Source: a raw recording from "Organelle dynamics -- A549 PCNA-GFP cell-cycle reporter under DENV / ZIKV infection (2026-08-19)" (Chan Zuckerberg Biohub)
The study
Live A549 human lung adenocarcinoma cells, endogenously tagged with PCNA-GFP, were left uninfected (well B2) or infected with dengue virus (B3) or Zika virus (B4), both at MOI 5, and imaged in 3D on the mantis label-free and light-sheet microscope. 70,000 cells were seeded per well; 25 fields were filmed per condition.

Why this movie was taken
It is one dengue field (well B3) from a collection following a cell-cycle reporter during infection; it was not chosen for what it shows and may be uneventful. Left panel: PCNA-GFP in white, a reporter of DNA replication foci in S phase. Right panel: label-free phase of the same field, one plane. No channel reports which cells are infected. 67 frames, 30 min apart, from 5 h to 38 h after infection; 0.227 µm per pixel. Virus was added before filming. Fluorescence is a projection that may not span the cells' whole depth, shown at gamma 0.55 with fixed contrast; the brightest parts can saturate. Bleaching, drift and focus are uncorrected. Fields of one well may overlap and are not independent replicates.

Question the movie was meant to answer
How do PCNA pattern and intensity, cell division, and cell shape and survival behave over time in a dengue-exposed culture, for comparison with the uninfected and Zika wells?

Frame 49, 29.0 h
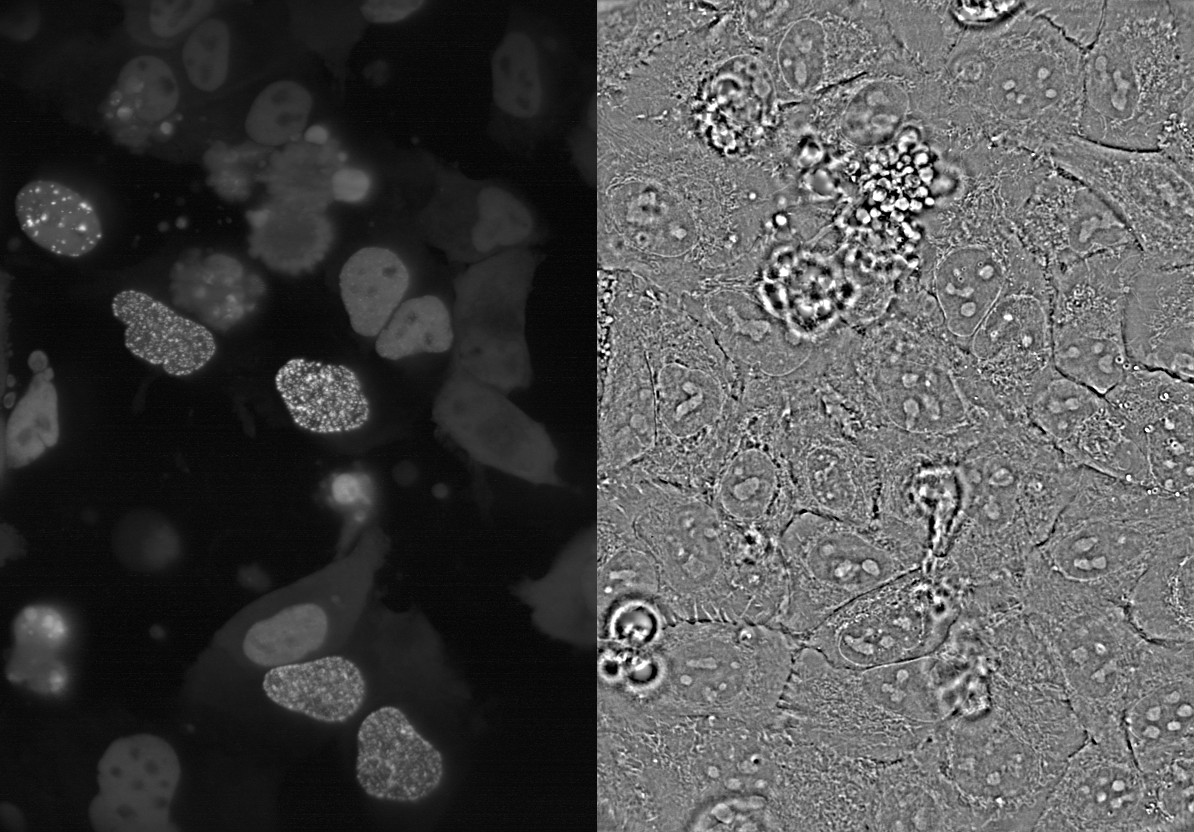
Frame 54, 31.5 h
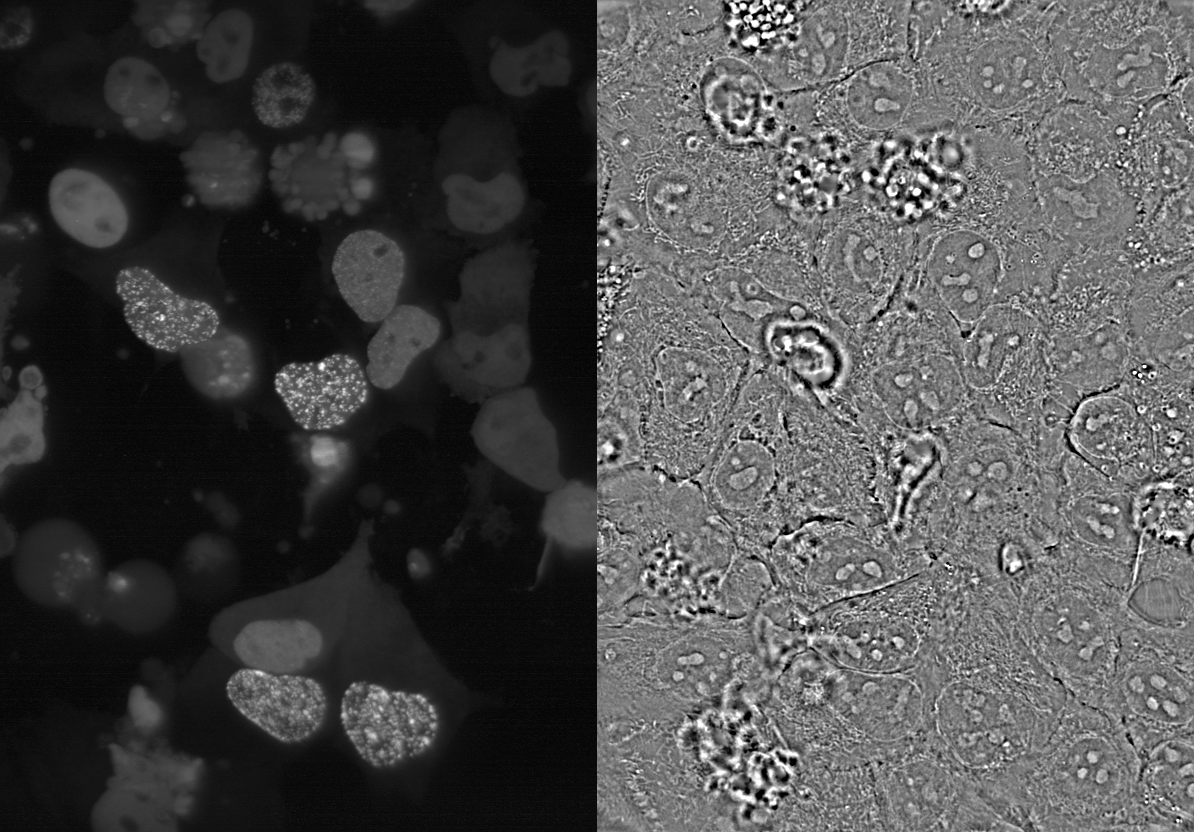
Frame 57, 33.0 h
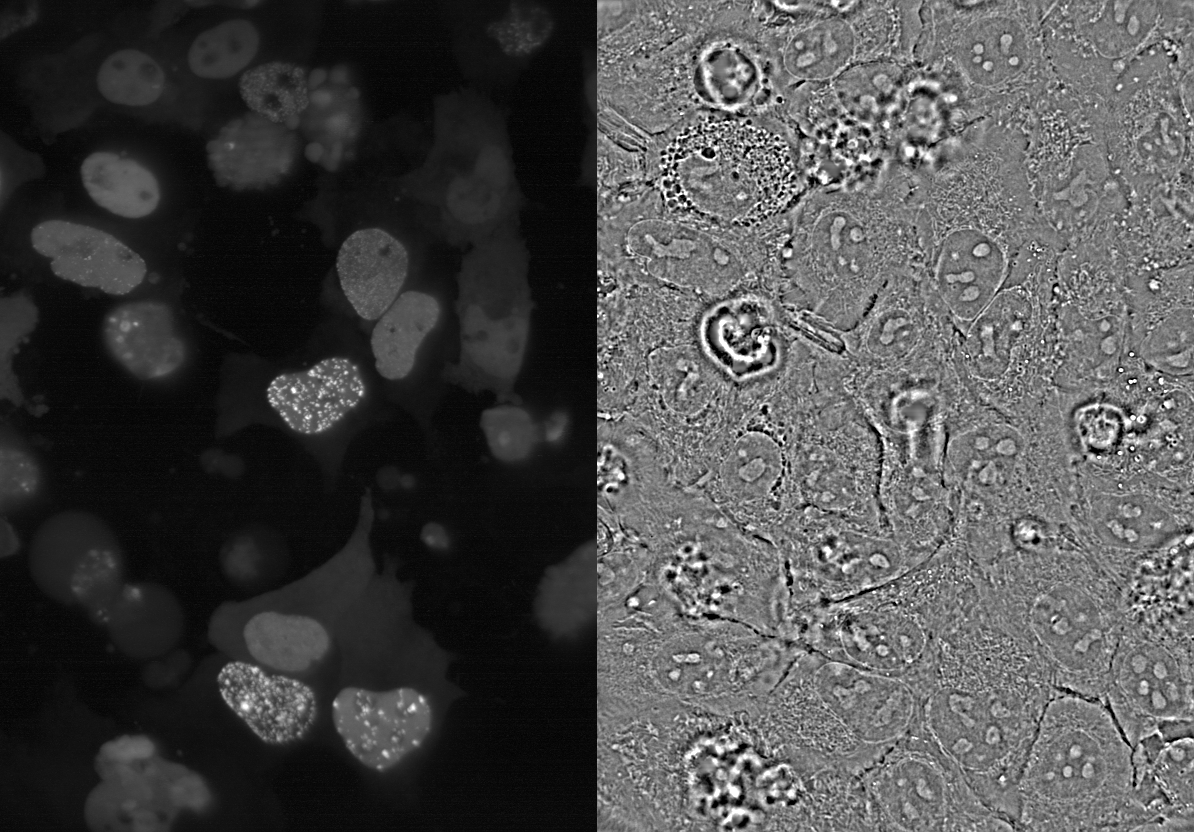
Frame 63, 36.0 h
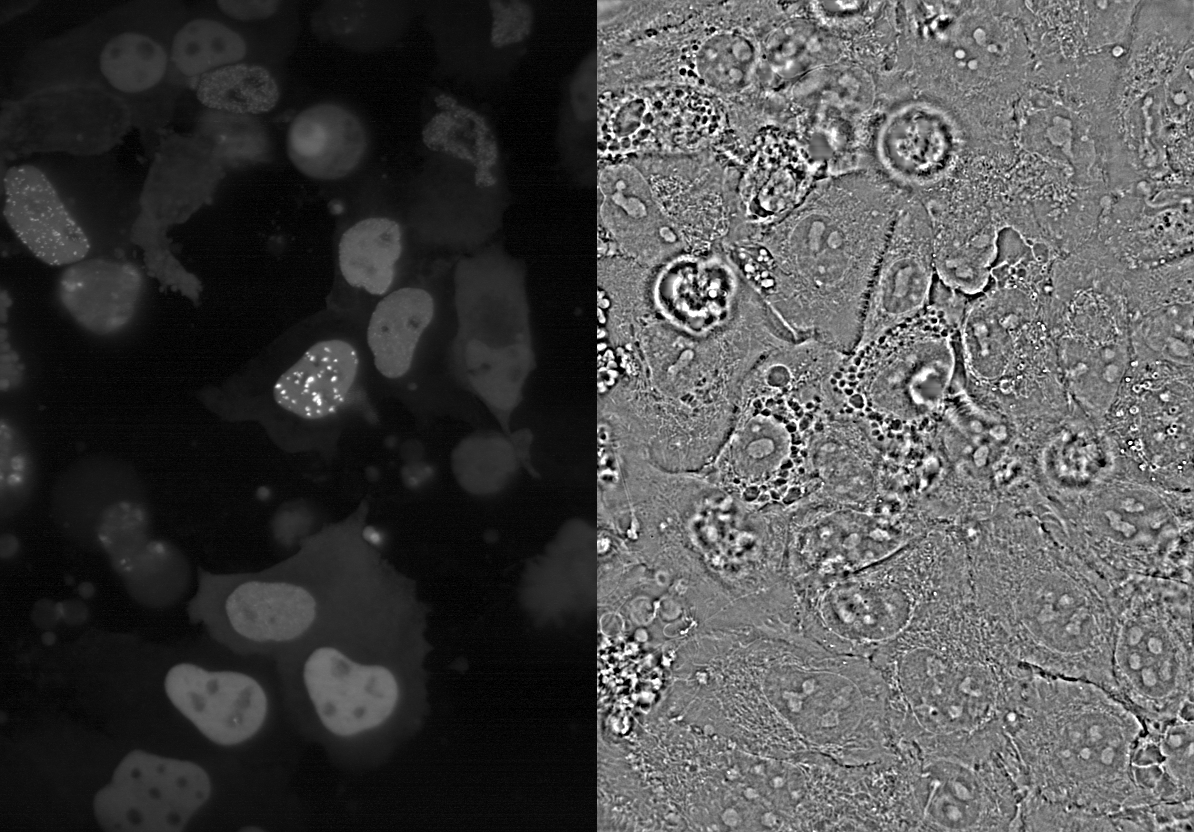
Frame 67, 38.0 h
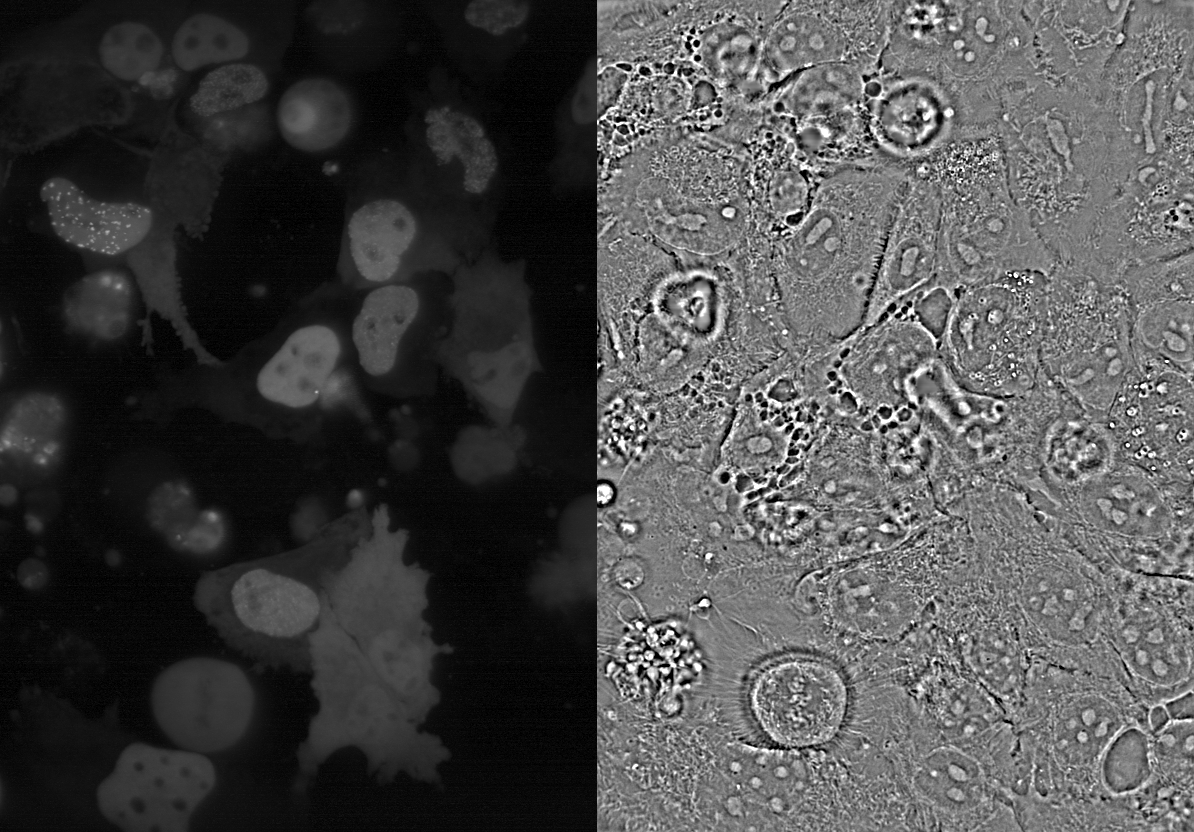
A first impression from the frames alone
A nucleus clears its PCNA foci after about 18 h, then rebuilds a dense focal pattern without dividing. Frames: foci appear at 14.5 h, persist to 32 h, thin at 32.5 h and are almost absent at 33-34 h. They return by 34.5 h as many discrete spots and persist to 38 h, brighter and sparser at the end. The nucleus can be followed by shape and by its corpse neighbour, and no mitosis intervenes. Knowledge: foci normally stay off until the next S phase after mitosis. Inference: fork restart after a global pause, re-replication or endocycle entry, or PCNA loading for repair. Foci throughout the nucleus argue against one local lesion.

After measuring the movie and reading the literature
DNA-copying marks vanish, then return, without division
In one dengue-exposed field, one nucleus lost the spots that mark DNA copying for about an hour and a half and regained them without dividing. Why is unknown, and whether the virus is involved is untested.

What could not be tested comes first: no EdU, DNA content, RPA, infection marker, raw z-stack or replicate wells. I therefore cannot show that replication stopped, or that virus was involved.

What is seen is firm for one nucleus. It gained PCNA foci at 14.5 h and kept them to 32 h. They thinned at 32.5 h, were almost absent at 33.0-34.0 h and were back at 34.5 h. Its focus index went 0.343, 0.043, 0.266, and foci numbered 56, 1, 50 at 32.0, 33.5 and 35.0 h. Its nucleoli identify it throughout and it did not divide. Other S nuclei kept sharp foci meanwhile.

Could the projection produce this? Edge sharpness fell in the gap, outline and area changed, and integrated signal dropped by about a quarter. But foci are visible at equally low edge sharpness at 37.5-38 h, so I hold an optical cause at about 7%.

My preferred reading, about 50%, is a pause with the same S phase resuming. By eye the fully coarse late pattern was absent before the gap and the patchy onset pattern absent after it. In one B3_0064 nucleus, lost foci returned and went on to a coarse late pattern. Several measurements oppose it in the target: its index before clearing was close to the lowest uninfected S exit (0.38) and above my cutoff for premature exits; its area had nearly doubled, as if S were almost complete; its index on return resembled S onset; and no coarse pattern followed by 38 h. Re-replication (25%) and repair loading (17%) stay open.

Does it repeat? There are 3 nuclei in one other dengue field (two clear, one weak) and 1 edge-clipped nucleus in the Zika field; 0 in a third dengue field and 0 in two uninfected fields. Per S-like nucleus-frame this is 4 of 1516 in dengue, 1 of 228 in Zika, 0 of 824 uninfected. About 2 would be expected in the uninfected fields at the dengue rate, so no difference is shown.

A side result is S exits with low peak: 17 of 37 dengue, 3 of 9 Zika, 0 of 19 uninfected; 14 of 35 in dengue after removing errors. Twelve of the 17 come from one field and the cutoff was set afterwards. It is a lead to score blind and does not explain the target.

The nearest paper opened is PMC11765805: hydroxyurea strips PCNA from forks and wash-out restores it in the same cell. What remains new is an unprompted case in virus-exposed cells, with cause unknown.

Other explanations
Re-replication or endocycle entry after a 1.5 h G2-like gap (about 25%). For: 18 h of foci, near-doubled area, index near that of late exits, return index like S onset. Against: no fully coarse pattern before, discrete pattern after, no area growth after (4780-5130 px at f63-67). Untested: DNA content.

PCNA loading for repair or late gap-filling (about 17%). For: sparse lasting foci after 36 h. Against: 50-54 foci at 34.5-35 h. Untested: RPA, gammaH2AX, EdU.

Focus, nuclear-height or projection effect (about 7%). For: lower edge sharpness and integrated signal, changed outline. Against: foci are seen at equal edge sharpness at f66-67; neighbours stay sharp; nucleoli are legible.

Tracking swap (about 1%). Against: nucleolar signature and continuous path.

As cause rather than event: local stress from dying neighbours, light, or well density is as open as virus. For: the target touches a corpse and a neighbour vacuolises from 32.5 h. Uninfected fields had fewer corpses only by impression; this was not measured.

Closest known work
Nearest, opened in passages: PMC11765805. Same: live PCNA foci dissolve (half-time about 2 min) and reload within minutes in the same cell, and S phase continues. Differs: imposed by hydroxyurea and its wash-out, no virus. Left as new: an unprompted on-off-on lasting 1.5 h or more in virus-exposed cells.

PMC6436092 (opened in passages): spontaneous ATR-CDK2 dips lower DNA synthesis transiently. Differs: graded, complete PCNA loss not reported in the passages read.

PMC7366693 (opened in passages): integrated stress response slows forks within 1 h, reversibly. Differs: no flavivirus, no PCNA movie in the passages read.

PMC9093132 (opened in passages): Zika, DNA damage and unscheduled mitosis in neural progenitors. Differs: no reversible S gap in the passages read.

PMC6914801 and PMC7619400 (opened in passages): PCNA unloading and fork restart, no virus.

PMC9937006 (not opened): coronavirus S-phase arrest.

The searches were limited and the quota was used up.

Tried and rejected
Trackers in checks merged the target with its corpse or, before f57, followed another nucleus; a check is used only for edge sharpness at f57-61 and f66-67, where positions match. A hand-seeded watershed replaced them.

The gap detector first missed the target; relaxing one criterion after the fact recovered it. Its sensitivity is tested on that one case, and gaps of one frame are missed.

Automated hits rejected by eye: B2_0136 f12-31 (ordinary late S, mitosis, G1); B3_0064 (155,255) (corpse overlap mimics return); B3_0064 (371,453) (dying or identity lost).

Low-peak S exits (<0.30): dengue 17 of 37, uninfected 0 of 19, Zika 3 of 9 (p = 0.0002 before corrections). By field: main 2 of 12, B3_0132 3 of 5, B3_0064 12 of 20, so one field supplies 12 of 17. By eye one is mistracked, one is a clipped late-S exit, and one nucleus is counted twice (f33 and f61), leaving 14 of 35; p was not recomputed. The cutoff was set after seeing data, cells are not independent, there is one well per condition, and some cases precede death. The result concerns premature clearing and does not include the target.

